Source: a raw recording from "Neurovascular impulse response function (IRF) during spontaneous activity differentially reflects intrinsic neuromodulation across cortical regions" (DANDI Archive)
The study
The authors image spontaneous activity across the dorsal cortex of awake, head-fixed mice and ask whether the coupling between neuronal activity and haemodynamics depends on neuromodulation. Pupil, whisking and body movement track arousal.

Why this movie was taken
It is one of many recordings, some made before and others at set times after noradrenergic receptor blockade. This one is 30 to 40 min after injection (drugs not named), in male Thy1-jRGECO1a mouse Thy1_307 (genotype listed as GRAB_NE), with a cannula and a window over one hemisphere, anterior up. No stimulus was given. Left: population neuronal calcium (jRGECO1a). Right: total haemoglobin, from reflectance; dilating vessels brighten. Both show the same field; no norepinephrine panel is shown. Grey is each pixel's clip median, brighter is more, darker is less; outside the exposed cortex is black. The excerpt lasts 54 s, 181 frames, 0.3 s apart; every second haemoglobin frame is interpolated. Calcium spans -12.5 to +21.8% dF/F, haemoglobin -4.1 to +2.8 uM. Images are smoothed and single cells are not resolved; vessel artefacts can remain, and motion and bleaching were not corrected for this clip. Spatial scale is not recorded.

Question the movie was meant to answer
With noradrenergic receptors blocked, how do spontaneous neuronal calcium and blood volume vary over time and across the cortex, and how are they related?

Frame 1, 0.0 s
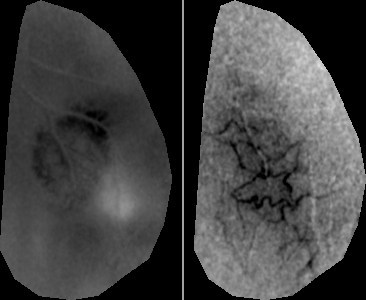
Under this window lies one hemisphere's dorsal cortex, with its straight edge along the midline. Thy1-driven jRGECO1a, mainly in excitatory neurons, reports pooled spiking and synaptic activity through intracellular calcium. Active neurons, interneurons and astrocytes normally prompt arteriolar smooth muscle to relax, so local blood volume rises about a second or more later. Locus coeruleus noradrenaline rises with arousal; it alters neuronal excitability and can constrict vessels. Blocking its receptors tests how much of the neuron-to-vessel relationship depends on that signal, although one post-injection clip without a baseline cannot isolate the drug effect.

Activity is now local rather than global. Neurons in a lateral, mid-posterior patch, probably barrel cortex, are about 4% above their median calcium, while populations in more medial patches, perhaps limb or trunk somatosensory cortex, are well below theirs, and most other cortex is slightly below. Blood volume does not mirror this map: a looping pial network over central cortex, probably arterial, holds about 2.5 to 3 uM less haemoglobin than its median, suggesting constriction, while frontal and anterolateral tissue is close to median. The active patch has no matching haemoglobin rise; its vessels may not yet have responded, but one frame cannot distinguish delay from weak coupling.

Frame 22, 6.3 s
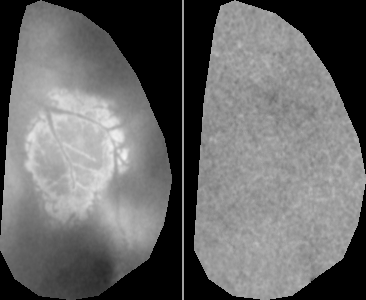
Cortical neurons are switching between widespread excitation and relative quiet, often within one 0.3 s step, while the vessels change more slowly. Calcium surges across the whole hemisphere at 0.3 s and again centrally at 1.2 s, falls in the centre by 2.1 s while a posterior population, probably visual cortex, stays active, and is high again centrally now while posterior cortex is quiet. Such swings suggest synchronised network states. The pupil is small, about 15% of eye diameter, and the body is still, which fits low arousal, although the blockade itself might constrict the pupil.

The central arterial network regains haemoglobin between 1.2 and 3.0 s, probably as smooth muscle relaxes after the early surges, although vessel-edge shifts suggest some motion. Posterior blood volume peaks about 1 uM above median at 4.2 to 4.8 s, roughly two to three seconds after local calcium was last sustained, then falls towards median, as a delayed neurovascular response would. The present central surge has no haemoglobin counterpart yet.

The central patch repeatedly reverses polarity within the same sharp, feathery border that follows vessels, and its core often reads lower than its rim. The same mouse before injection shows bright, vessel-edged central patches but no weak core, so a brightness-dependent recording effect probably distorts signal size there.

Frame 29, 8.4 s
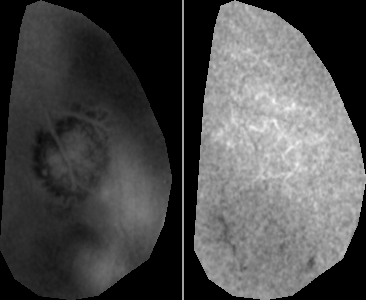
Cortical neurons are cycling between synchronous excitation and quiet faster than the vessels can follow. Central calcium is high at 6.3, 6.9, 7.5 and 8.1 s and falls back in each single 0.3 s step between, so it alternates at about 1.7 cycles per second, the fastest rhythm this sampling can show; the true rhythm may be faster. By 8.4 s most populations are well below median, with lateral and posterolateral ones relatively spared. This resembles the slow, delta-range up-and-down states known from quiet wakefulness, drowsiness or sleep, and the small pupil and still body are consistent with such a state.

The vessels seem to integrate these bursts. The central branching network, probably pial arterioles, gains about 1 uM of haemoglobin from 7.2 to 8.4 s, beginning about a second after the first surges, supplying the response previously missing. A posteromedial vessel meanwhile keeps losing haemoglobin, below median since 6.6 s, after posterior neurons fell quiet, perhaps as its tone recovers. Regional, delayed coupling thus seems to persist after the blockade, although its strength cannot be judged without a baseline.

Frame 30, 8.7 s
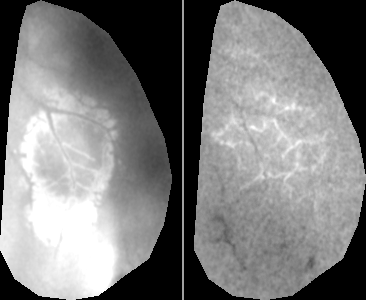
Cortical neurons leave the quiet state together within one 0.3 s step, but this burst has a different map. Calcium climbs to the display ceiling, at least 22% above median, through posterior and posteromedial cortex, probably retrosplenial, posterior parietal and medial visual populations, and rises strongly along the midline, medial frontal cortex and centrally. Mid-lateral neurons, relatively spared a moment ago, stay near median, and anterolateral ones remain slightly below. A shared recurrent or thalamic drive probably recruits the medial network while lateral sensory cortex is in another phase. Vessels hold position, so gross movement is an unlikely cause. The sharp, feathery border now reaches well behind the central patch, so the size of the jump there is still unsafe.

The central pial branches stand out further, extending toward the midline, which continues the filling attributed to earlier surges, although this haemoglobin frame is interpolated. Posterior vessels remain low beneath the strongest activity. This is too early for a response, making them a useful test of delayed coupling over the next two seconds.

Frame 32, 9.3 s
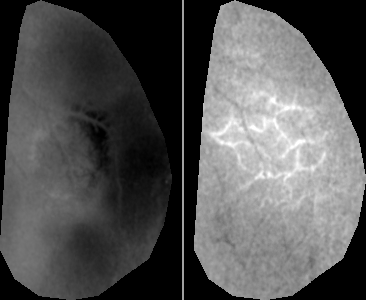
Neurons across the hemisphere fall from the burst into a shared quiet state, probably because recurrent excitation fails as inhibition and adaptation build up. The order differs by region. By 9.0 s, the posterior population that led the burst, probably visual cortex, has already dropped from the display ceiling to about median, and lateral cortex has sunk below it. Midline neurons, probably retrosplenial, and part of the central region stay clearly above median at 9.0 s, and by 9.3 s only midline and posteromedial remnants are above. Lateral cortex, relatively spared in the 8.4 s trough, is now the most suppressed, so successive quiet states differ in pattern. In Thy1-jRGECO1a lines fluorescence halves within about 0.11 to 0.18 s [PMC6181368], so the indicator can follow most of a fall this fast.

Meanwhile the central pial network, probably arteriolar, gains haemoglobin, with branches near the midline and behind standing out more. This fits continued dilation from earlier bursts. Posterior vessels drift back toward median only 0.6 s after their burst, which could be an early response or recovery already under way; the delayed-coupling test remains open.

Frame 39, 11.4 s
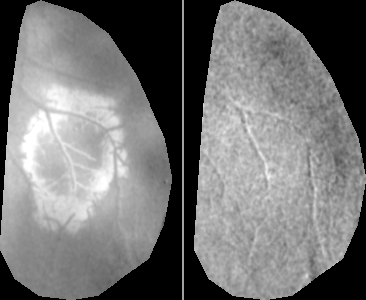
Cortical neurons leave an even deeper shared quiet state with a widespread burst that central cortex then repeats. A posterior population, probably visual cortex, fires briefly at 9.9 s, but nearly all cortex is silent at 10.2 s. At 10.5 s calcium jumps above median across the whole hemisphere within one step, weakest in the central core. Central neurons fall quiet again by 10.8 s while posterior ones stay active, then central activity surges over the next 0.6 s as posterior calcium ebbs. Shared thalamic or recurrent drive probably starts the first burst, and local circuits may stagger what follows. The central zone again splits into a very active rim and a weaker core, which probably reflects the recording rather than weaker neurons.

The central pial network stays full until about 10.2 s, some 2 uM above median, then loses more than half of that excess by 11.4 s, as a delayed response to the quiet from 9.3 s would. Paired bright and dark vessel edges indicate brain movement, so some of this loss may be artefact. Posterior arterioles gain about 1 uM after the 8.7 s burst, peaking around 10.2 to 10.8 s but only 0.3 uM above median: delayed coupling, though modest for so strong a burst.

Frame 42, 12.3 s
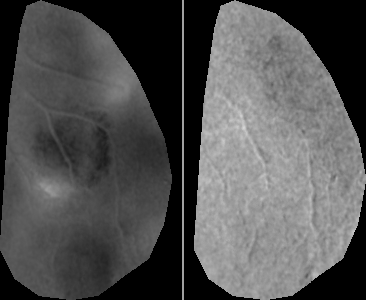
Neurons across the hemisphere drop out of the surge in sequence, and silence advances from lateral toward medial cortex. Lateral calcium falls by 11.7 s and is deepest at 12.0 s, while a population just behind the central zone, perhaps medial parietal or visual cortex, briefly intensifies and then falls. Medial central neurons stay modestly active until 12.0 s and are mostly below median by 12.3 s. Small anterolateral and posteromedial groups are now active, so the quiet state is incomplete; local recurrent circuits or thalamic input probably sustain them.

At 11.4 and 11.7 s, fine vessels over the central core, which contain no indicator, read higher than the tissue around them. That suggests a signal ceiling in the core rather than weaker neurons.

Central arterioles finish emptying, reaching about median by 12.0 s, roughly two and a half seconds after the quiet that began at 9.3 s; the surge at 11.4 s has not yet reversed this. The lines that now stand out are straight vessels, probably veins, whose contrast shifts with movement. Anterolateral blood volume sinks further, about 0.7 uM below median by 12.0 s.

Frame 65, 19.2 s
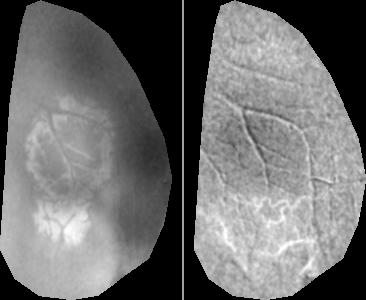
Posterior neurons, probably visual and neighbouring medial cortex, provide a stronger test of coupling, and their vessels respond late. After near-global silence at 13.5 s, frontal, central and lateral (probably barrel) populations surge together at 14.4 s. Posterior calcium is then high at 14.7, 15.3 and 15.6 s, reaches the display ceiling at 16.2 s and is nearly as high at 16.8 s, with brief gaps between. By 18.0 s these neurons are silent, yet tortuous posterior vessels, probably pial arterioles, are about 1 uM above median. They are fuller at 19.2 s, about 1.6 uM above and three seconds after the 16.2 s peak, mostly without paired edges, so movement explains them poorly. Smooth muscle probably relaxed in response to summed activity, including another posterior burst at 18.3 s; the renewed burst at 19.2 s is too recent to contribute.

Central tissue, whose neurons were mostly quiet from 15.6 to 18.0 s, stays near its median, so the posterior dilation is regional. Frontal and lateral tissue rises by only about 0.5 uM, weak responses to bursts as large as 11 to 15%. Straight central vessels converging on the midline are probably veins; they change sign with paired edges between samples, which suggests movement.

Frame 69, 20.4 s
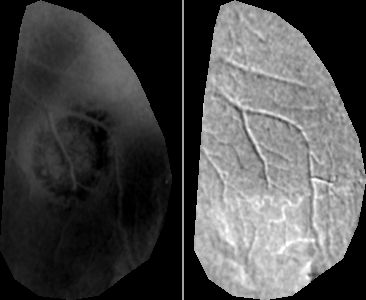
Neurons across the hemisphere collapse into another shared quiet state, but posterior cortex fires once more on the way down. The posterior population, probably visual cortex, is already well below median at 19.8 s, rebounds at 20.1 s, and is deeply silent by 20.4 s. The central zone falls silent first along its lateral side, then medially, repeating the earlier lateral-to-medial sequence. Frontolateral neurons recover to near median as the rest fall, so local circuits or thalamic input probably keep regions partly independent.

The vessels outlast these switches. Tortuous posterior arterioles stay about 1.5 uM above median and the tissue around them about 1 uM above, with neither losing blood while the neurons beneath fall silent, as slow smooth-muscle relaxation would allow. Central tissue edges up to about median by 20.4 s, about 1.2 s after its burst, too small a change to be strong evidence. The straight central vessels go from dark to faint to strongly bright with paired edges across successive samples 0.6 s apart: movement or undersampled breathing, rather than dilation, best explains them.

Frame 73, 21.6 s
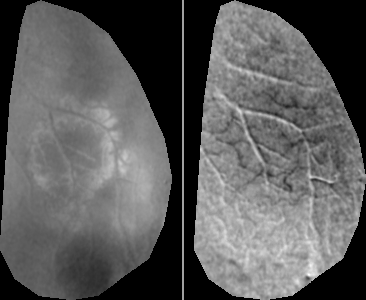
Cortical neurons leave the quiet state region by region. Posterior neurons, probably visual cortex, rise first at 20.7 s but subside by 21.0 s, as a small frontolateral group peaks and central neurons reach a deep trough. Midline and posterolateral populations recover at 21.3 s, then lateral, probably barrel, cortex and the central rim surge at 21.6 s while a posterior patch falls silent. Recurrent connections or staggered thalamic input could produce this order, though 0.3 s sampling may miss faster steps.

Vessels respond to the preceding quiet rather than the new surge. Tortuous central pial branches, probably arterioles, progressively lose haemoglobin from 21.0 s, about a second after central activity collapsed, and are about 1.4 uM below median by 21.6 s, probably as smooth muscle regains tone. Anterolateral tissue loses about 1 uM and frontal and lateral tissue also empties, so part of this constriction is shared. Posterior arterioles and the tissue around them lose roughly half of their excess together but stay above median. The falling arterioles keep their shape while straight vessels shift with movement, so movement is not the main cause.

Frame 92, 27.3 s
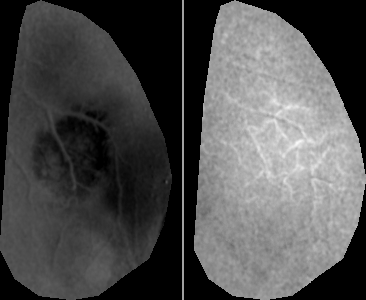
The cortical arterioles swing from constriction to dilation, while the neurons beneath them pass through several brief bursts and silences. Central neurons surge at 22.5 s, more strongly at 23.7 to 24.0 s and 24.6 s, and again with lateral cortex at 25.8 s, with deep silences at 25.5 and 27.3 s. Their tortuous pial branches keep losing haemoglobin until about 22.8 s, 2.5 uM below median, refill from 23.4 s, cross median at about 25 s and are fullest near 27.0 s above neurons that are falling silent. The first surge probably started the relaxation and the later ones, the last about 1.2 s earlier, extended it.

The same branches reverse sign without strong paired edges, so genuine changes in tone explain this better than movement does. Posterior neurons are also active at 23.4 and 24.6 s, but their arterioles recover only to just below median.

Blood volume also climbs from its trough hemisphere-wide, even in frontal cortex, where neurons were less active. That suggests a slow shared component: summed activity, spontaneous vasomotion or a systemic change. Pupil size, whisking and body movement stay nearly constant, giving no sign of an arousal shift.

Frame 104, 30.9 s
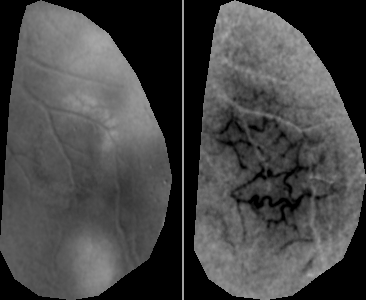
The central pial arterioles go from dilated to strongly constricted in about three seconds. They lose their excess haemoglobin by 28.2 s and keep emptying to about 3 uM below median by 30.6 to 30.9 s. The coiled branches, possibly collaterals between arterial territories, go first, followed by branches toward the midline. Straight vessels, probably veins, shift from sample to sample with paired edges, whereas the arterioles empty steadily, so movement is not the main cause.

Central neurons are mostly silent from 27.3 to 30.3 s and last surged strongly at 25.8 s, so the loss fits a withdrawal of vasodilator drive. Lateral, frontal and much of posterior cortex is also mostly below median over these seconds, and blood volume falls there too, though less. A small posterior patch, probably visual, fires from 30.0 s, reaching only about 5% above median at 30.9 s, and medial frontal neurons become active only then; both are too weak or too recent to oppose the constriction. Shared neuronal quiet could therefore explain much of this, although myogenic vasomotion, a systemic change or residual noradrenergic signalling may add to it.

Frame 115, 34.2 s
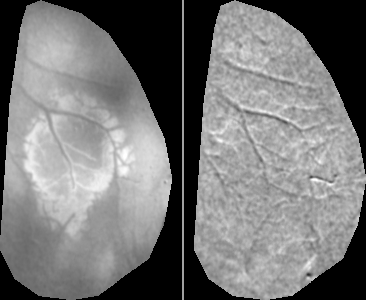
Central arterioles relax from strong constriction as cortical neurons resume firing. After a shared quiet at 31.5 s, lateral, probably barrel, cortex fires first at 31.8 s, and at 32.1 s calcium surges across most of the hemisphere, reaching the display ceiling in posterolateral cortex and strong around the central zone. The pial network is still 3 uM depleted at 32.4 s, has regained about half of that by 33.0 s and is near median by 33.6 s. This roughly one-second delay suits activity-driven smooth-muscle relaxation, though rebound from vasomotion could coincide. Lateral tissue regains about 2 uM over the same period, so it responds too, ending slightly above median with no larger rise despite its stronger calcium; response size does not track calcium simply.

Neurons continue cycling faster than the vessels: central populations surge at 33.0 to 33.3 s and fall silent at 33.6 s while lateral neurons stay active, the reverse of the earlier lateral-first silencing. They surge again at 33.9 and 34.2 s, leaving posterior cortex less active.

The straight vessels vanish, return and reverse contrast with paired edges, probably through movement, while the arterioles' recovery is sustained.

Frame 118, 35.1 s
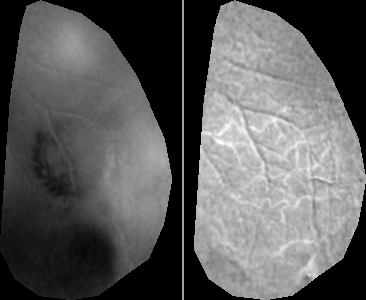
Cortical neurons shut down region by region as the central arterioles carry on dilating. Lateral, probably barrel, populations weaken first at 34.5 s, as a small group just behind the central zone fires intensely. That burst is gone by 34.8 s, when lateral cortex is at median, frontolateral neurons are suppressed and a rounded posterior patch, probably visual cortex, begins to fall silent. By 35.1 s silence is deep across posterior cortex and the medial central rim, yet lateral and medial frontal neurons have already rebounded. Lateral cortex thus dips before medial cortex but recovers before medial cortex falls, so this is not a simple advancing silence; regions restart separately, perhaps through local recurrence or thalamic input.

Tortuous pial branches fill steadily from 34.2 s and surrounding tissue gains haemoglobin, while the straight vessels go low. These opposite signs argue against simple movement. Smooth muscle is probably relaxing after the repeated surges between 32.1 and 34.2 s. Posterior arterioles fill too, consistent with activity there until 34.5 s although the neurons are now silent, and frontal blood volume rises little, so the dilation is regional rather than uniformly systemic.

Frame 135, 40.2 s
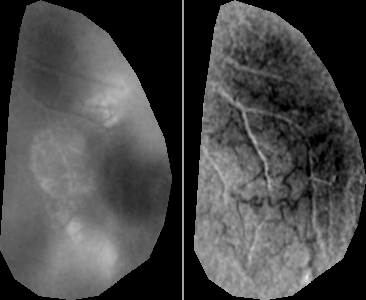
Cortical neurons produce a very strong posterior burst and then a prolonged quiet, while arterioles that were already dilated hold and then constrict. At 36.0 s posterior, probably visual and retrosplenial, calcium reaches the display ceiling. By 36.9 s much of it has ebbed, while central neurons remain active and lateral, probably barrel, cortex is silent.

Central arterioles are already 2.1 uM above median at 36.0 s, from earlier surges, and peak near 2.2 uM at 37.2 s. Posterior arterioles gain only about 0.3 uM by 37.2 s, a small delayed response to so large a burst. Frontal tissue barely changes.

Calcium is low across most cortex from 37.2 to 39.9 s, even after haemoglobin falls, so absorption by blood alone cannot explain it. Blood loss begins in frontal and lateral tissue by 37.8 s and reaches central arterioles by 39.0 s, which are 2.5 uM below median at 40.2 s. It is greatest where the burst was missed and least posteriorly, supporting regional coupling. Posterior, central and frontolateral neurons have restarted by 40.2 s, too recently for their vessels to respond. Whisking rises slightly at 36 to 38 s with no clear pupil or body change, so a brief arousal could contribute to the constriction.

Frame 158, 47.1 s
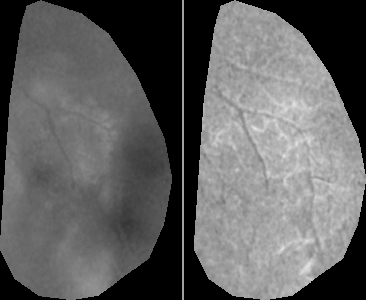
Vascular constriction shifts from frontal and lateral cortex to the centre, then gives way to dilation, broadly following local neuronal activity. The whole hemisphere fires at 40.5 s, most strongly in lateral, probably barrel, and medial frontal cortex. Frontolateral neurons then keep firing from 42.0 to 44.4 s and lateral neurons from 42.9 to 44.1 s. Blood volume recovers there first, and by 43.8 s frontolateral tissue is slightly above median. Core and medial central neurons stay mostly low from 41.1 to 44.7 s, and their tortuous arterioles remain about 3 uM below median, as expected if vasodilator drive is withdrawn; the brief central burst at 40.5 s did not reopen them.

Central branches begin reopening on their lateral side from about 43.8 s, next to lateral and rim neurons active since 42.3 s, while medial branches stay shut until after 45.0 s. Dilation therefore spreads from lateral to medial, perhaps first through local drive or conduction along vessel walls. Strong surges at 45.0 and 45.6 s then precede refilling of the whole network, which is above median by 46.8 s, with blood volume modestly raised nearly hemisphere-wide by 47.1 s. The straight vessels still shift with movement.

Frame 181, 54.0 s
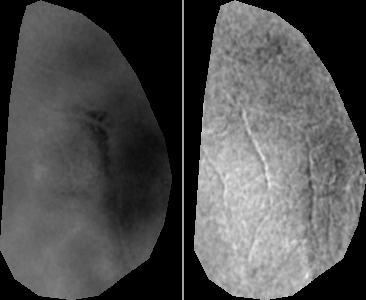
Central neurons keep bursting, and their arterioles sum the bursts into one large, slow dilation that gives way to a shared constriction. Central calcium surges repeatedly from 47.7 to 48.6 s and at 49.2 to 49.5 s, then again at 50.4 s with medial frontal and lateral, probably barrel, cortex. The tortuous pial network fills progressively and peaks about 2.4 uM above median at 50.4 to 51.0 s, still nearly full at 51.6 s when lateral and frontolateral neurons are quiet, as delayed smooth-muscle relaxation predicts. Fine vessels again outshine the core, so a signal ceiling still makes burst size there unreliable.

The frontal and lateral burst at 50.4 s leaves little vascular trace: frontal haemoglobin does not rise, lateral tissue merely holds about 0.6 uM above median, and both fall below median by 52.8 s. Central arterioles lose their excess by 54.0 s, despite another surge at 52.8 to 53.1 s, while medial and posterior tissue stays fuller. Withdrawn dilator drive plus a broader component probably explains this. Whisking and body movement rise slightly at 52 to 54 s as the constriction develops, so a brief arousal may contribute. The clip therefore shows delayed but regionally uneven coupling after injection; alone, it cannot show what the blockade changed.

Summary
Cortical neurons repeatedly switch between shared excitation and quiet, often within one 0.3 s step, while pial arterioles respond more slowly, probably by relaxing smooth muscle in response to summed activity. The pupil is small throughout, shrinking from 15% to about 7% of eye diameter, and the body is nearly still, so the mouse may be drowsy or asleep; head-fixed mice often sleep, with large blood-volume swings [PMC7758068]. Central arterioles are constricted at 0.0 s and fullest at 10.2 s. Posterior arterioles fill to about 1.6 uM above median at 19 to 20 s, after posterior bursts from 14.7 to 18.3 s. Central branches constrict until 22.8 s, dilate by 27.0 s, constrict about 3 uM below median by 30.9 s and return to median by 33.6 s, as neurons resume bursting. They are full again at 36.0 to 37.2 s, strongly constricted by 40.2 s, and reopen from the lateral side at about 43.8 s. A last dilation peaks at 50.4 to 51.0 s. By 54.0 s frontal and lateral tissue has lost blood volume, while medial and posterior tissue stays fuller.

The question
The movie answers this partly. After injection, calcium varies quickly and regionally, while blood volume varies over several seconds. They are clearly related: regional haemoglobin follows smoothed local calcium by about 2 s (correlation about 0.7 at 2.1 s centrally), and regions still follow their own calcium once the hemisphere mean is removed. Coupling is uneven: very strong posterior bursts at 8.7 and 36.0 s add little, and the frontal burst at 50.4 s leaves no clear trace. A broader component recurs (22.8, 30.9, 40.2 s); in other mice a global blood-volume component correlates with pupil size [PMC4922613]. Movement and a probable calcium signal ceiling in the central core limit this. A pre-injection clip of this mouse shows a shorter lag, about 0.3 s, while other post-injection clips show 1.8 to 3.0 s, including one from a second mouse with a wide pupil. That hints that blockade slows or removes an early component, but arousal differs, with one baseline clip and undisclosed drugs, so the effect is not established.

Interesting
1. Connected pial arterioles dilate in segments: anterior and central branches stand out at 9.3 s, but coiled and posterior branches do at 20.4 s. Collaterals between arterial territories may be controlled locally. I am fairly confident of the pattern, less of the vessel type. Two-photon diameter and flow imaging of both segments would test it.

2. The constrictions after 37.2 and 52 s both come first in frontal and lateral tissue, as whisking rises slightly (36 to 38 and 52 to 54 s); earlier constrictions at 21 and 28 s have no such movement. Brief arousals may constrict vessels even after blockade, or low local activity may suffice. Confidence is low, from two events. Full recordings aligned to whisking, with electrophysiology and heart rate, would separate these causes.

3. Silence often reaches lateral before medial cortex (around 12, 20 and 37 s), suggesting a preferred route through corticocortical or thalamic circuits, but at 33.6 s medial cortex fell silent first. Confidence is low, given few events and 0.3 s sampling. Faster imaging with multisite electrophysiology, then thalamic inactivation, would test it.

